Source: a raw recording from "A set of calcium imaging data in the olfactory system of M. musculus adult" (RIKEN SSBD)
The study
In vivo two-photon GCaMP imaging (Olympus FV1000) of sensory neurons, their axon terminals in glomeruli, and mitral/tufted cells, comparing activity during nasal airflow and during odors at several dilutions.

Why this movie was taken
It is one trial of a concentration series (acetophenone and guaiacol at several dilutions), and is a blank, no-odor trial (inferred from the file name). The mouse is alive and tracheotomized, with artificial sniffing, one cycle per 0.6 s (inferred). GCaMP3, brighter when calcium rises, is imaged in mitral/tufted cells, inferred to be dendrites in glomeruli; nothing in the frames is labelled. Both panels show the same 453 x 24 µm strip, 0.66 µm per pixel, enlarged 3x. Top: fluorescence in gray, fixed contrast, lightly smoothed. Bottom: dF/F against the mean of 48-53 s, 4 µm blur: black no change, red +30%, yellow +80%, white +150% or more, blue -25%, cyan -50%. There are 214 frames, 0.103 s apart, each the mean of 3 scans, covering 48.0-69.9 s of a 73 s recording. Odor trials in this series start at about 55 s (inferred); no stimulus or breathing trace exists. There is no motion or bleaching correction, so movement, focus shifts or bleaching can alter both panels.

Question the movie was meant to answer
Without odor, does fluorescence in this strip change over time, where, and is any change linked to the sniff cycle or to the time when odor would be given?

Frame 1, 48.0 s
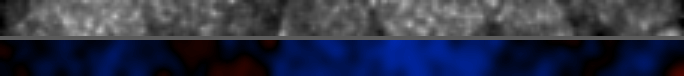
In a living mouse's olfactory bulb, mitral and tufted cells send apical dendrites into glomeruli, where sensory axons that share one odorant receptor converge. Those axons release glutamate, which depolarizes the dendritic tufts and lets calcium in through NMDA receptors and voltage-gated channels, while local interneurons restrain them. The finely mottled patches, tens of micrometres wide and separated by darker gaps, fit tufts packed into neighbouring glomeruli, with the gaps probably periglomerular cells or vessels.

Other work shows that many olfactory sensory neurons also respond to airflow, and that in anesthetized mice most glomeruli follow the sniff rhythm without odor [PMC7378796], so artificial sniffing alone could drive these tufts every 0.6 s, about six frames. GCaMP3 decays over hundreds of milliseconds, so it would blur such a rhythm. This blank trial asks what the tufts do without odor, including after about 55 s, when odor would normally arrive.

The tufts are now quiet to slightly below their own average: of two adjacent central patches, the larger sits about 13% and the smaller about 9% under the 48-53 s mean, while the others are within about 6% of theirs. Because that mean includes the next five seconds, the deficit implies that these two become brighter at some point before 53 s. It may be a trough in ongoing glomerular activity or between sniffs, but a focus shift could mimic it.

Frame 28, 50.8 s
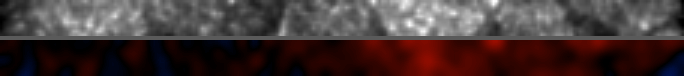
Without odor, the tufts rise and fall with every sniff-length cycle, about once per 0.6 s, and each glomerulus keeps its own delay. The larger central glomerulus peaks 10-14% above its mean at 48.3, 48.9, 49.4, 50.1 and 50.7 s and falls 11-13% below it between peaks; 50.8 s is just past the last peak. This confirms the brightening predicted earlier and shows that 48.0 s was an ordinary trough.

The smaller central and large end glomeruli peak with it to within a few hundredths of a second. The patch beyond the larger central one and the far-end patch follow about 0.1 s later, and the dimmer patch beside the large end glomerulus about 0.2 s later, so it is often high when the others are low.

The period matches the artificial sniff. Probably airflow-driven receptor axons excite each glomerulus at its own delay, with local inhibition shaping the timing. The tissue moves sideways by far less than a micrometre, too little to explain these swings, though a small breathing-linked focus change could add to the shared part.

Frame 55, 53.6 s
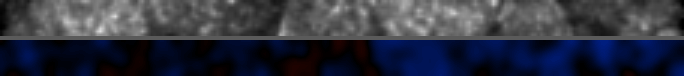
Still before the time when odor would arrive, the tufts keep cycling with each sniff around a stable level. The larger central glomerulus peaks 8-11% above its mean at 51.3, 51.9, 52.5 and 53.1 s and falls 9-14% below it in between; it is now rising from its latest trough. A fall of about 23 points in 0.3 s is far too fast and reversible for bleaching. It is plausible for calcium being cleared from dendrites between volleys, since GCaMP3 transients in beating heart cells decay in about 0.2 s [PMC4630588].

The large end glomerulus peaks with it, while the dimmer patch peaks about 0.2 s later in every cycle, at 50.9, 51.5, 52.1, 52.7 and 53.2 s. One cycle is unusually strong in the smaller central glomerulus alone, 16% above its mean at 52.5 s, so drive can vary in a single glomerulus from sniff to sniff. The constant delays again fit receptor axons differing in airflow sensitivity or latency, plus inhibition.

A bright structure at the far edge is also more prominent from 51.1 s. The rest of the tissue holds its position, so this is a local change, perhaps one neurite or cell moving slightly into focus.

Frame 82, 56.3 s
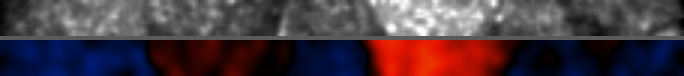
One glomerulus gains a strong extra drive on top of the sniff cycle. After ordinary peaks of 8-10% through 54.9 s and a normal trough at 55.2 s, the tufts of the larger central glomerulus jump within two frames to about 44% above their mean at 55.5 s. They still follow the sniff, dropping to 24% at 55.8 s, reaching 50% at 56.1 s with spots above 60%, and standing near 29% now on the next fall.

The rise fills the glomerulus and stops at its borders, as expected if axons sharing one receptor drive all its tufts, with gap junctions and glutamate spillover probably synchronizing them. Unchanged position and mottling and lack of a matching rise next door make a focus shift unlikely.

The onset falls within a sniff or so of the odor responses in other trials of this series, despite the blank label. Residual acetophenone or guaiacol is a poor explanation: at the dilutions sampled, acetophenone suppresses this glomerulus while exciting others, and weak guaiacol excites its neighbours more. A valve-linked airflow change, or vapour from the solvent or line, fits better; a spontaneous burst cannot be excluded.

The smaller central and large end glomeruli dip about 10% at 55.8 s, within their usual troughs, so lateral inhibition is not shown.

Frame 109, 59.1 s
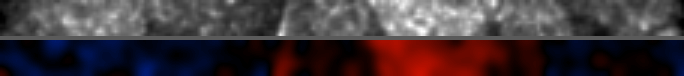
The extra excitation in the larger central glomerulus fades gradually, sniff by sniff, rather than switching off. Its successive peaks are about 39% above the mean at 56.7 s, 31% at 57.4 s, 22% at 57.9 and 58.5 s and 17% now, while the troughs between them sink from 17% to just below the mean. Averaged over each cycle, the elevation falls from about 37% near 56 s to 6% at 59 s.

A fast onset followed by a decline over several sniffs fits a maintained but adapting input: receptor axons may fire less as they adapt, presynaptic and periglomerular inhibition may build up, or the stimulus itself may dissipate. The preserved sniff swing, still about 20-25 points, shows that the phasic drive continues underneath.

Nearby tufts are less affected. The patch next to it has one strong cycle, 15% above its mean at 57.4 s, without a sustained rise. The large end glomerulus sinks slowly, its peaks now just under its mean, while the dimmer and smaller central patches keep cycling around theirs. The slow loss at the end is a separate, local change, from weaker drive or slight focus drift.

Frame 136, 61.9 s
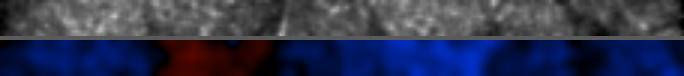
The tufts of the larger central glomerulus finish their decline, and then one unusually large cycle sweeps most of the strip. The larger glomerulus peaks about 15% above its mean at 59.7 and 60.3 s, 13% at 61.0 s and 10% at 61.5 s, with troughs deepening from 8% to 15% below; it is in such a trough now. Its excitation since 55.4 s has therefore drained away over about six seconds.

At 61.4-61.7 s the large end glomerulus, whose peaks had been at or below its mean, leaps to 10% above. The smaller central one reaches 11%, the far-end patch 8%, and the dimmer patch follows in its usual late place at 13%. The same end and smaller central glomeruli also jump in this cycle in the odor trials examined from this series. This probably marks the end of the stimulus window, when switching back the line changes nasal airflow for a sniff. The blank would then deliver a mechanical or solvent stimulus from about 55.3 to 61.4 s.

The dimmer patch's lag of about 0.2 s persists in every cycle, and the large end glomerulus peaks slightly ahead of the larger central one. The image does not shift sideways during the large cycle, although a brief focus change could enlarge it.

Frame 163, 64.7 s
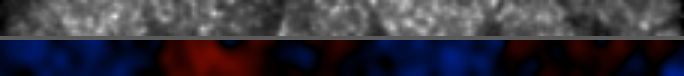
The larger central glomerulus drops into an undershoot: its tufts keep their sniff cycle, but around a lower level. Within a second of the large cycle at 61.5 s its peaks fall to 3-6% below its mean (62.1-63.3 s) and its troughs to 22-23% below. Averaged over a cycle it is about 14% under by 63 s. Recovery has begun, since peaks just reach its mean at 63.9 and 64.6 s.

The swing within each sniff remains about 17-20 points, so airflow-driven axons still pace this glomerulus nearly as strongly; what falls is the tonic level. An after-effect of the preceding excitation fits well, because that excitation had only just ended, and the same glomerulus undershoots after its guaiacol responses in other trials of this series. Adapted receptor axons, lingering periglomerular and presynaptic inhibition, or afterhyperpolarization could each lower resting calcium.

Its neighbours argue against uniform bleaching or a brain-wide loss of drive. The smaller central glomerulus peaks 8-11% above its mean at 62.7-63.9 s, and the dimmer patch peaks 7-10% above in every cycle, still about 0.2 s late. Slow local focus drift could contribute.

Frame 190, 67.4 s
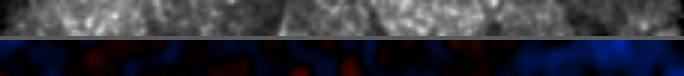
The tufts of the larger central glomerulus recover partly and then settle at a lower level. From 65.1 to 66.9 s every sniff brings them to their mean or up to 3% above it, with troughs 18-20% below, easing to 14% by 67.2 s; they are now on the next upswing. The cycle average rises only from about 14% to 8% under the mean. The undershoot was therefore partly reversible, which argues against bleaching as the main cause. The swing of about 20 points is close to that before 55 s, so what remains reduced is mainly the resting level, from lower tonic input, more tonic inhibition or slow focus drift.

Other glomeruli change independently. The patch beyond the larger central one has a single strong response, 11% above its mean at 67.0 s, while the large end glomerulus has its two weakest peaks, 5-7% below its mean, at 66.3 and 66.8 s. Opposite changes in the same second point to local drive rather than a focus shift of the whole strip.

The dimmer patch still peaks about 0.2 s after the central glomeruli in each cycle, up to 9% at 67.1 s. The link to airflow remains an inference without a breathing trace, but the period matches the sniff.

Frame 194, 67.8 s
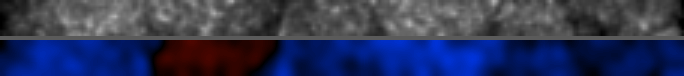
The tufts run through the fall of one sniff in their established order: most glomeruli peak almost together and the dimmer patch follows. The two central glomeruli climb from their means to about 7% above at 67.5 s, then fall to 6-10% under by 67.7 s, and the larger one is about 17% under now. The large end glomerulus makes only a small peak at 67.5 s and is already below its mean by 67.6 s. The dimmer patch instead rises through 67.6 s, peaks near 9% at about 67.7 s and is still raised now, filling its borders.

This lag of about 0.2 s fits receptor axons that respond later in the airflow cycle, or inhibition delaying the response. The larger glomerulus loses about 24 points in 0.3 s. The sharp fall probably reflects calcium clearance; a breathing-linked focus change could exaggerate it.

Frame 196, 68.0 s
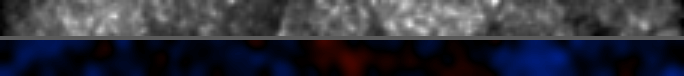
The tufts begin their next upswing in the usual order, with the central glomeruli rising as the dimmer patch declines. The dimmer patch falls from about 6% above its mean to just above it by 67.9 s and slightly below it now. Over the same interval the smaller central glomerulus recovers first, to about 4% above. The larger one stays 15-17% under until 67.9 s, then reaches its mean within one frame. The large end glomerulus also recovers nearly to its mean, while the patch beyond the larger central one remains about 9% under.

The central glomeruli were last rising through their means at about 67.4 s, so the 0.6 s spacing holds. A fresh volley of glutamate from airflow-sensitive axons would probably produce such an abrupt calcium rise. A breathing-linked focus change would share this period and could add to the broad, rapid brightening, but the dimmer patch's opposite change argues against it being the sole cause.

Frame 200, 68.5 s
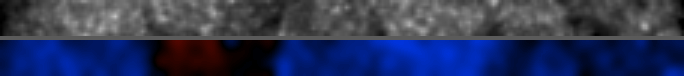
The tufts complete another cycle in the same order as the last, so the glomerulus-specific delays repeat from one sniff to the next. The two central glomeruli peak at about 68.2 s, the smaller 7% and the larger only 3% above its mean, return to about their means by 68.3 s and are well below by 68.4 s; the larger is now about 18% under. The patch beyond it and the one at the far end peak about one frame later, at 68.3 s. The dimmer patch peaks last, at about 7% from 68.3 to 68.4 s, and is still slightly raised while all the others are low. The large end glomerulus barely regains its mean before falling.

Central and dimmer peaks each come 0.6-0.7 s after their previous ones, as airflow pacing predicts. Probably each receptor population fires at its own airflow phase, with inhibition cutting the response short. A breathing-linked focus change could deepen the shared fall, but would not readily explain a staggered sequence that respects glomerular borders.

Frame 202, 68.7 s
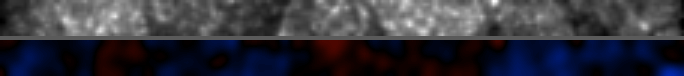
The tufts start a third upswing in the same order, so each glomerulus keeps its own delay across successive sniffs. The smaller central glomerulus again leads, returning from 11% below its mean to about it by 68.6 s and reaching 4% above now. The larger one is still about 11% under at 68.6 s, then comes up to its mean one frame later. The dimmer patch falls from about 3% above its mean to slightly below it, as the large end glomerulus recovers. The patch beyond the larger central one and the far-end patch lag, still about 6% and 3% under.

The larger glomerulus last regained its mean near 68.0 s and before that near 67.4 s, so the spacing stays close to the 0.6 s sniff. Airflow-sensitive axons probably deliver a fresh volley of glutamate each cycle, earlier to some glomeruli than others. Its mottling brightens in place, as calcium entry would produce, though breathing-linked refocusing could add to this.

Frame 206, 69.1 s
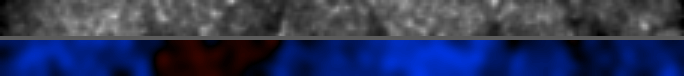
The tufts complete a third sniff-length cycle in the same order, and the larger central glomerulus swings as far as before although its peak is low. The two central glomeruli peak at 68.7-68.8 s, the smaller about 5% and the larger only about 1% above its mean, against 7% and 3% for the larger in the two previous cycles. It is below its mean by 68.9 s and about 19% under now. That drop of about 20 points matches the previous cycle, so each volley is probably as effective as before and only the level it rides on has slipped slightly. The far-end patch peaks at 68.8 s. The dimmer patch then reaches 9-10% at 68.9-69.0 s, and is the only one still raised now.

Central and dimmer peaks again come 0.5-0.6 s after their predecessors. Receptor axons probably drive each glomerulus at a fixed phase, with its resting level set separately by tonic input and local inhibition. A breathing-linked focus change may deepen the larger glomerulus's fast fall, but uniform dimming cannot explain the dimmer patch's rise within its own borders.

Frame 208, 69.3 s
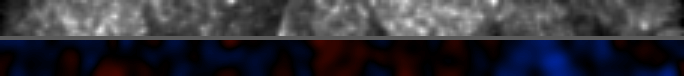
The tufts begin a fourth upswing in the same order, so the larger central glomerulus keeps its timing despite its lowered level. The smaller central glomerulus leads, rising from about 10% below its mean to 3% below at 69.2 s and 4% above now. The larger one is still about 11% under at 69.2 s, then reaches its mean one frame later. The dimmer patch falls to its mean and slightly below, while the large end glomerulus recovers to its mean. The patch beyond the larger central one again lags, about 8% under, although the far-end patch has nearly recovered.

The larger glomerulus has now regained its mean near 67.4, 68.0, 68.7 and 69.3 s, close to the 0.6 s sniff. Airflow-driven axons probably release glutamate anew each cycle, at a fixed delay for each glomerulus. The mottling and a thin bright edge beside the smaller central glomerulus also sharpen, so breathing-linked refocusing probably adds to the rise.

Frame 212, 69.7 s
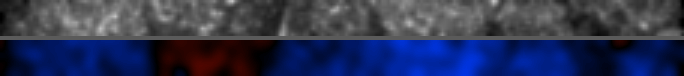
The tufts complete a fourth sniff-length cycle in the same order. The smaller central glomerulus is about 4% above its mean at 69.3 s, and the larger one gets only 2% above at 69.4 s. Both are below by 69.5 s, and the larger is now about 17% under, a fall of 19 points that is close to its earlier ones. The far-end patch peaks near 8% at 69.4 s and outlasts them by a frame. The dimmer patch peaks last, at about 11% around 69.5-69.6 s, and is already declining.

Its peak again follows the previous one by about 0.6 s, so airflow-driven axons remain the likeliest pacemaker. The larger glomerulus probably receives its usual volley each sniff, but from a lower resting level left by less tonic input or more local inhibition. A breathing-linked focus change may deepen the widespread fall, but not the dimmer patch's opposite rise.

Without odor, then, activity cycles at the sniff period with glomerulus-specific delays. The elevation that began at 55.4 s remains a single event, and its timing suggests the stimulus valve or line rather than the sniff.

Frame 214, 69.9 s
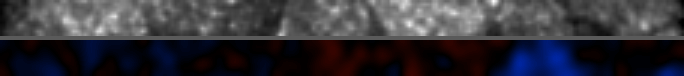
The tufts begin a fifth upswing with the same relative timing, so the glomerulus-specific delays hold to the end of the movie. The dimmer patch falls to about its mean by 69.8 s as the smaller central glomerulus nears its own, still ahead of the larger one at about 7% under. Now the smaller is about 4% above, and the larger is at its mean or just above. The large end and far-end patches are back near their means, while the patch beyond the larger central one lags at about 10% under.

The larger glomerulus has regained its mean near 67.4, 68.0, 68.7, 69.3 and 69.9 s, matching the inferred 0.6 s sniff. Airflow-sensitive axons probably renew glutamate release each cycle, with receptor type and local inhibition setting the delay. Breathing-linked refocusing may enlarge the shared swings, and without a breathing trace the link remains inferred. The recording ends before this cycle's peak can be judged.

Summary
Mitral and tufted cell dendrites receive glutamate from receptor axons in glomeruli, while interneurons restrain them; GCaMP3 reports the resulting calcium. No odor was intended, yet the inferred tufts cycled about once per 0.6 s from the first frame to the last, 36 times. Each glomerulus kept its own delay: the large end and two central glomeruli peaked almost together, the far patches about 0.1 s later and the dimmer patch about 0.2 s later. Airflow-driven axons probably pace this, with inhibition shaping each response; breathing-linked focus changes may enlarge the shared swings.

Slower changes ride on this rhythm. At 55.4 s the larger central glomerulus jumped, peaking at 44% and 50% above its mean in the next two sniffs, then faded sniff by sniff to 10% at 61.5 s. At 61.4-61.7 s one enlarged cycle swept most of the strip. The larger glomerulus then undershot, averaging 14% below its mean by 63 s, and recovered only to about 8% below. Its sniff swing stayed near 20 points.

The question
The movie answers most of it. Fluorescence clearly changes without odor, glomerulus by glomerulus, and the dominant change has the period of the artificial sniff in every glomerulus measured. Lateral movement is far too small to explain it. Without a breathing trace, phase relative to inhalation is unknown, and axial movement cannot be excluded.

A change is also linked to the time when odor would be given. The larger central glomerulus rises within a sniff or so of the odor-trial onset, and the enlarged cycle at 61.4-61.7 s matches a jump of the same end and smaller central glomeruli in the four odor trials compared. Two coincidences in one blank suggest a valve-linked airflow change or solvent vapour, but one trial cannot prove it. This blank is therefore not an unstimulated baseline between about 55 and 61 s.

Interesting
1. The dimmer patch peaks about 0.18 s after the larger central glomerulus throughout, with a spread of only about 15 ms between stretches of the movie. Its receptor axons may respond later in airflow, inhibition may delay it, or its signal may come more from mitral than tufted dendrites: in anesthetized mice without odor, mitral cells depolarize about 0.2 s after tufted cells [PMC7378796]. I am confident of the lag, not its cause. Image axon terminals and tufts together with a pressure trace, vary the sniff period, and block local inhibition; a structural marker would control for focus.

2. One glomerulus responds strongly to the blank. Residual test odor is a poor fit, since at the sampled dilutions acetophenone suppresses this glomerulus while driving others, and dilute guaiacol drives its neighbours more. It may detect a flow change or a solvent. The event is clear; its cause is open. Compare many blanks with clean tubing, valve-only and solvent-only trials, and randomized onset times.

3. After the response, this glomerulus keeps its sniff swing but loses tonic level. It also undershoots after guaiacol in other trials, so this is probably an after-effect of excitation: adapted axons, lingering presynaptic inhibition or afterhyperpolarization. I am moderately sure, since local focus drift could contribute. Test with longer motion-corrected recordings, axonal glutamate imaging and GABA-B receptor block.

